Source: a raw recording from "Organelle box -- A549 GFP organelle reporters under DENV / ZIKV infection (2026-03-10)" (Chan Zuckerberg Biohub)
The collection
Live human lung adenocarcinoma A549 cells, each well carrying one GFP-tagged organelle marker, were imaged in 3D every 6 hours on a spinning-disk confocal in two uninfected wells, a Dengue-virus well and a Zika-virus well, to follow organelles and cell state over time with and without infection.

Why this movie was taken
It is one uninfected control field (well B3) of 31 for this marker, from wells A3 and B3; nobody chose it for what it shows. Left panel: GFP-tagged ACTB, a marker for the actin cytoskeleton, as the archive's maximum projection, which may not span the whole cell depth; gamma 0.7, fixed contrast, brightest parts can saturate. Right panel: label-free phase of the same field, one plane, reconstructed from brightfield. There is no separate nuclear or infection marker. Scale 0.353 µm per pixel. Four frames, at 0, 6, 12 and 18 h after the first frame; cells can move, divide or detach unseen between frames. Bleaching, drift and focus are uncorrected. Fields of one well may overlap and are not independent replicates.

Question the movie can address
What do the shape, arrangement, number and ACTB-GFP signal of uninfected cells do over 18 h, as a baseline for the infected wells?

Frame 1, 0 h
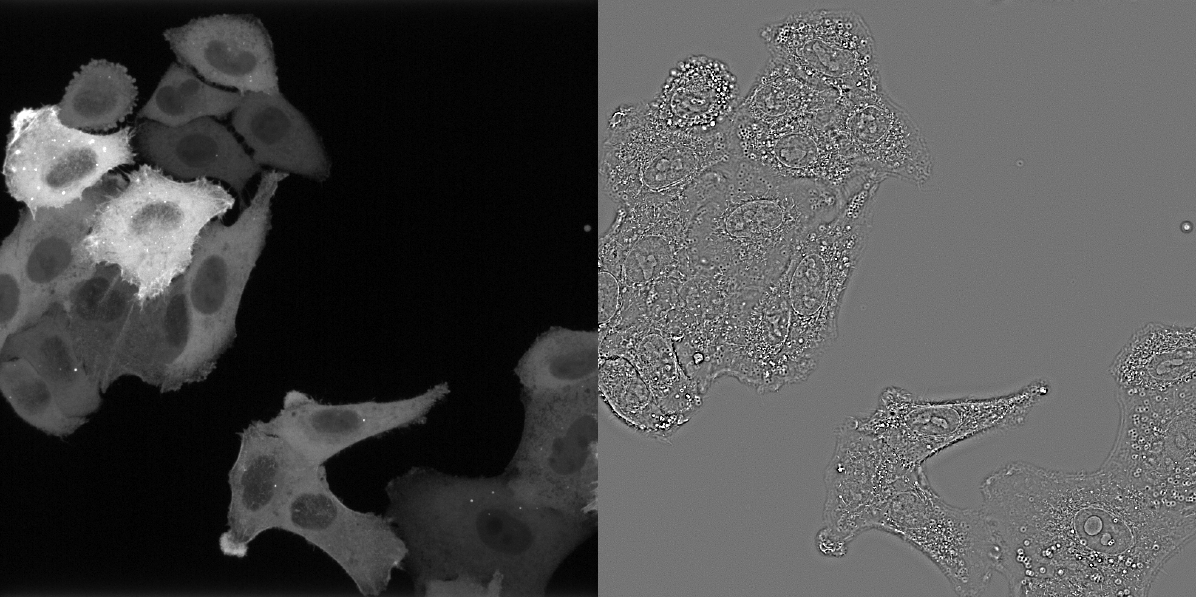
These A549 cells are epithelial tumour cells that spread, crawl and hold on to neighbours by continually assembling and disassembling actin. Beta-actin shuttles between a soluble monomer pool and filaments that push out edges, form contractile bundles and brace cell contacts. ACTB-GFP reports both pools, so a brighter cell has more tagged actin (or is thicker), not necessarily more filaments. The 18 h series sets the uninfected baseline against which virus-driven changes in shape, number or actin can be judged.

At the start the culture is subconfluent, with cohesive islands bordering open substrate. Most cells carry smooth cytoplasmic signal and darker nuclei, consistent with a large soluble pool, while a few thin, straight cables in the larger island are probably stress fibres. Two neighbouring cells there far outshine the rest, most likely through unequal expression of the tag; their margins bristle with filopodia-like spikes or retraction fibres, and the bright puncta in both, larger in the outer one, could be actin patches or tag aggregates. A compact cell at the island's edge is covered in small, rounded protrusions, suggesting blebbing during rounding, poor attachment or stress. In a separate small group, ACTB-rich knobs cap two corners and one cell reaches a long, tapered process into free space, so it is polarised, though one frame cannot say whether it is extending or retracting. One cell in the upper cluster appears to have two nuclei or a lobed one.

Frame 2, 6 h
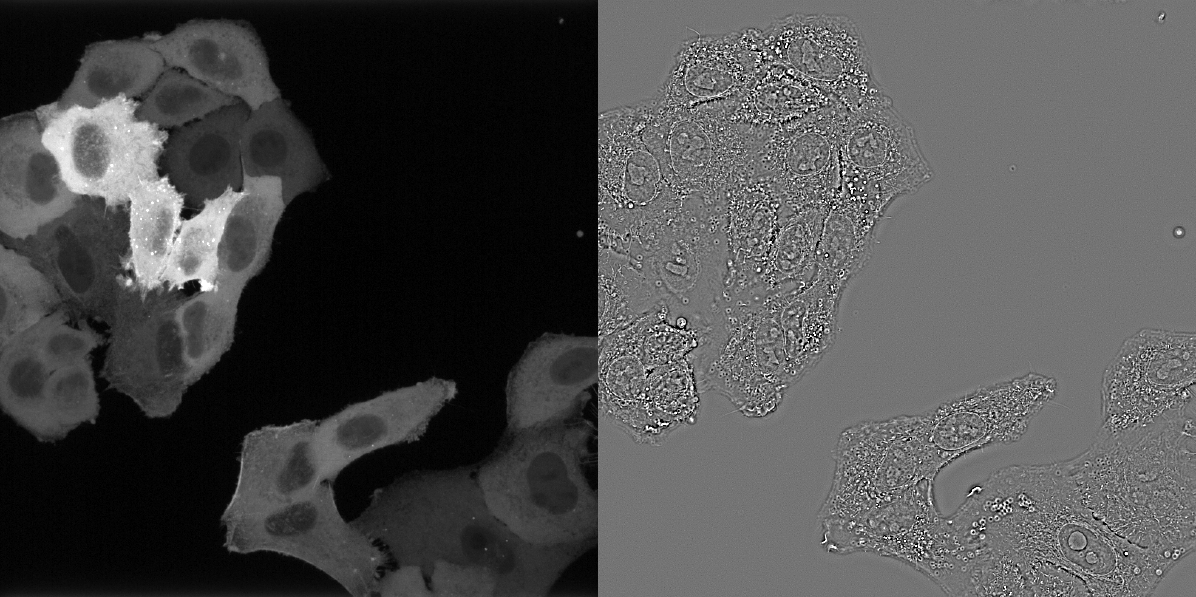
The island is proliferating and rearranging while staying cohesive. Three ACTB-GFP-rich cells now stand where there were two, and the two smaller ones lie side by side. One bright cell has probably divided unseen, passing its high expression to both daughters. Their place favours the inner cell as the parent, but both cells had puncta, so this stays uncertain. The compact group at the island's lower end now shows three nuclei where two were visible, two of them in small, granular cells side by side, which also suggests a division, although a cell could have crossed the field edge. The moderately expressing cell along the free edge may have divided too, since two nuclei now lie in that stretch, though a neighbour could have moved in.

The blebbing cell has apparently flattened into the island's edge with a smooth outline, so it was probably respreading rather than dying. In the small group, the knobs at the corners have gone, and the long process has roughly doubled in width, to about 19 µm, while the nucleus moved about 10 µm outward and the tip hardly advanced. That fits an anchored process along which the cell body advanced, probably by actomyosin contraction, with spreading filling it out. The earlier double-looking nucleus now appears single, favouring a lobed shape.

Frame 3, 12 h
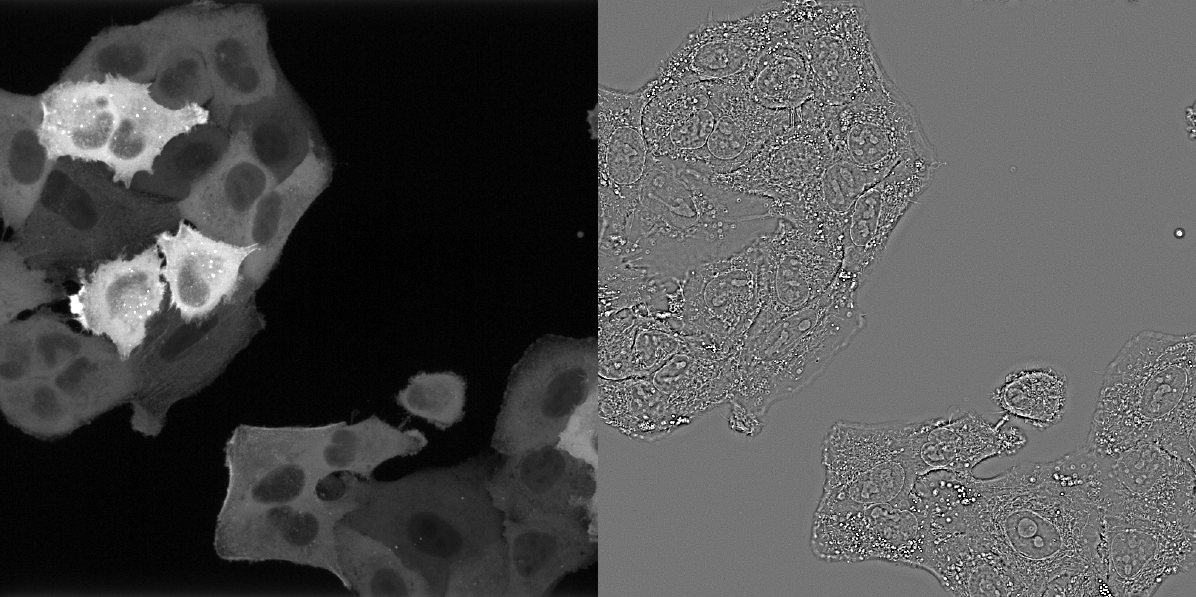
The larger ACTB-GFP-rich cell has probably gone through mitosis without completing cytokinesis. It held one nucleus at 6 h and now has two side by side, each roughly half the earlier one's area, with a small nucleus-like body about 5 µm across nearby and no visible boundary between them. The two nuclei have separate rounded outlines in phase, so a lobed nucleus is unlikely, and their halved size favours division over fusion. If the small body is a micronucleus, a chromosome was probably missegregated, but without DNA and membrane markers two tightly apposed daughters remain possible.

The two smaller bright cells have moved away from it and partly from each other, keeping their puncta and spiky margins, so neighbours are exchanging contacts within a cohesive island. The two moderately expressing cells have apparently crawled up the free edge, the lower one by at least 45 µm, leaving a dim cell on the border. Dim cells there and between the bright ones carry parallel, fibrous actin, probably stress fibres bearing tension.

In the small group, the long process has shortened and a compact cell of matching ACTB-GFP level sits just beyond it, joined by a thin strand, while the nucleus behind the process is smaller than at 6 h. An unseen division with a daughter pulling away would explain this, although a migrating cell making contact could too. Uninfected cells therefore also round up and appear multinucleate.

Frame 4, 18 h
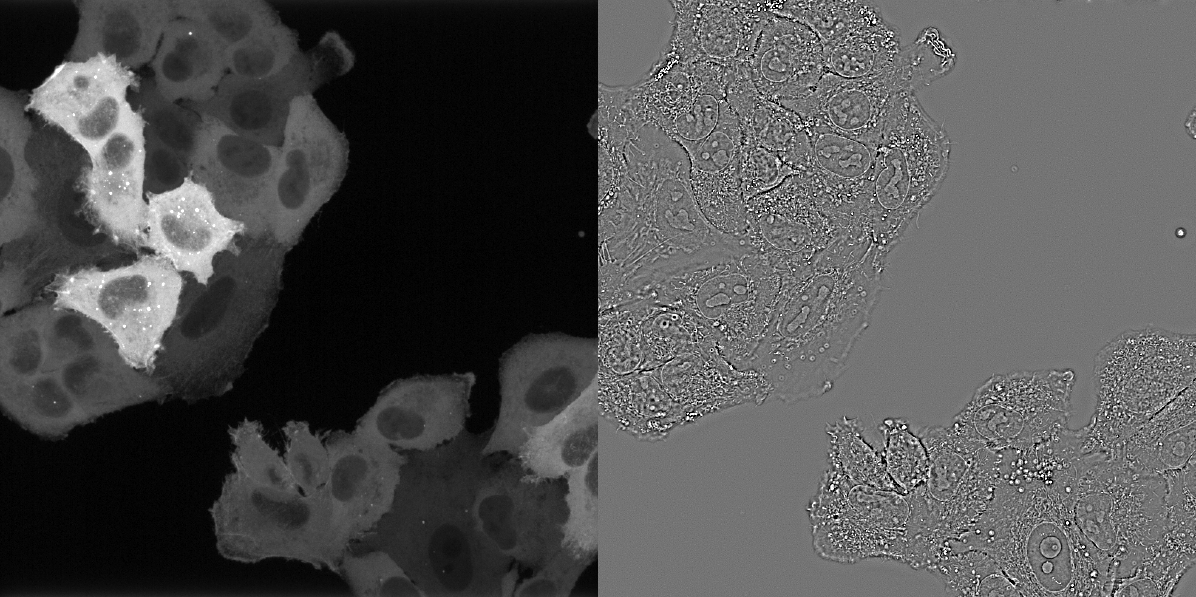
The cells keep dividing and exchanging neighbours while they renew their edges. The larger ACTB-GFP-rich cell has stretched into a two-ended shape with its two nuclei in line. No boundary crosses its waist, which fits a binucleate cell, though tightly joined daughters remain possible. The small body persists, about 15 µm from the upper nucleus, favouring a micronucleus. Its lower end now meets one of the smaller bright cells. The other has lost the intense actin patch at its margin and spread, so that patch was probably a transient contractile or ruffling edge. Two small dim cells with a boundary between them now lie against the binucleate cell, where one dim cell of matching signal lay before, probably new daughters.

The dim cell on the free border has lost its blunt tail, probably by rear retraction, and keeps the broad, thin lamella that already fringed it, while another dim process with a ruffled, club-shaped end now projects from the island's upper edge.

In the small group, the compact cell has apparently spread, rejoined its neighbours and met the adjacent island, narrowing the gap between them. Two small, spiky cells now stand where the border was straight, and one of the two large nuclei beside that border is gone, so they are probably daughters respreading. Uninfected actin thus reorganises within 6 h without visible collapse.

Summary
A549 cells cycle beta-actin between soluble monomers and filaments, which lets them push out edges, pull on the substrate and hold on to neighbours. Over 18 h these uninfected cells crawled, exchanged neighbours and probably divided several times, while their islands stayed cohesive. Between 0 and 6 h, two ACTB-GFP-rich cells became three, most likely by an unseen division, a third nucleus appeared in the compact group at the island's lower end, and the blebbing cell apparently respread into the island. In the small group, the nucleus advanced along a long process that broadened, as expected if actomyosin pulled the cell body along an anchored extension. By 12 h the larger bright cell held two nuclei, a compact cell stood beyond the shortened process, joined by a thin strand, and moderately expressing cells had moved up the free edge. By 18 h the bright cell had elongated with no visible boundary between its nuclei, the compact cell had apparently rejoined its group, and two small cell pairs, one spiky in the small group and one dim beside the bright cell, had probably arisen by division. A dim cell at the island border lost its blunt tail and kept a broad lamella.

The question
Partly answered. All four frames show that uninfected cells change outline, protrusions and contacts within 6 h without general rounding or collapse of actin. Cell-covered area rises from about 40% to 53% of the field, through spreading, division and cells entering; it also rose in two other uninfected fields (45 to 64% and 36 to 63%). Nuclear number probably rises in every interval (bright cells and the lower compact group at 0 to 6 h, the larger bright cell and the small group at 6 to 12 h, the small group and a dim cell at 12 to 18 h), but cells crossing the field edge and unseen divisions prevent a firm count. ACTB-GFP differs strongly between cells, and the median signal of the bright cells stays within about 6%. Smaller changes cannot be separated from bleaching, spreading or focus. Blebbing (0 h), a compact rounded cell (12 h) and apparent binucleation (12 and 18 h) therefore cannot alone be taken as infection effects, and another uninfected field of this well also shows rounded and apparently binucleate cells. One field cannot give their frequency.

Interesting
1. The larger bright cell probably became binucleate with a micronucleus, persisting from 12 to 18 h. This could reflect cytokinesis failure with chromosome missegregation, perhaps promoted by tagged actin, since actin-GFP has been reported to alter actin dynamics in cytokinesis (cited in PMC4769141). Confidence is moderate: each nucleus has about half the earlier area, which argues against fusion, but tightly joined daughters remain possible. DNA and membrane labels imaged every few minutes, across expression levels, would test it.

2. Puncta are most conspicuous in the bright cells and are present in all three after the probable division. Counted the same way at each time, they rose from 28 at 0 h to 67 at 18 h, faster than the area of these cells, although focus may contribute. They may be tag aggregates, endocytic actin patches or actin on vesicles. Their persistence as a population is clear, their identity is not. Phalloidin, cortactin and endosome markers, plus FRAP, would separate these.

3. The compact group at the island's lower end went from two visible nuclei to three by 6 h and four by 12 h while staying tightly packed. Phase shows boundaries between several of the nuclei, so these are probably separate cells, perhaps daughters held together by strong adhesion. The fourth nucleus first appeared at the field edge and may have entered from outside. Confidence is low to moderate. E-cadherin and DNA labelling with lineage tracking would decide.

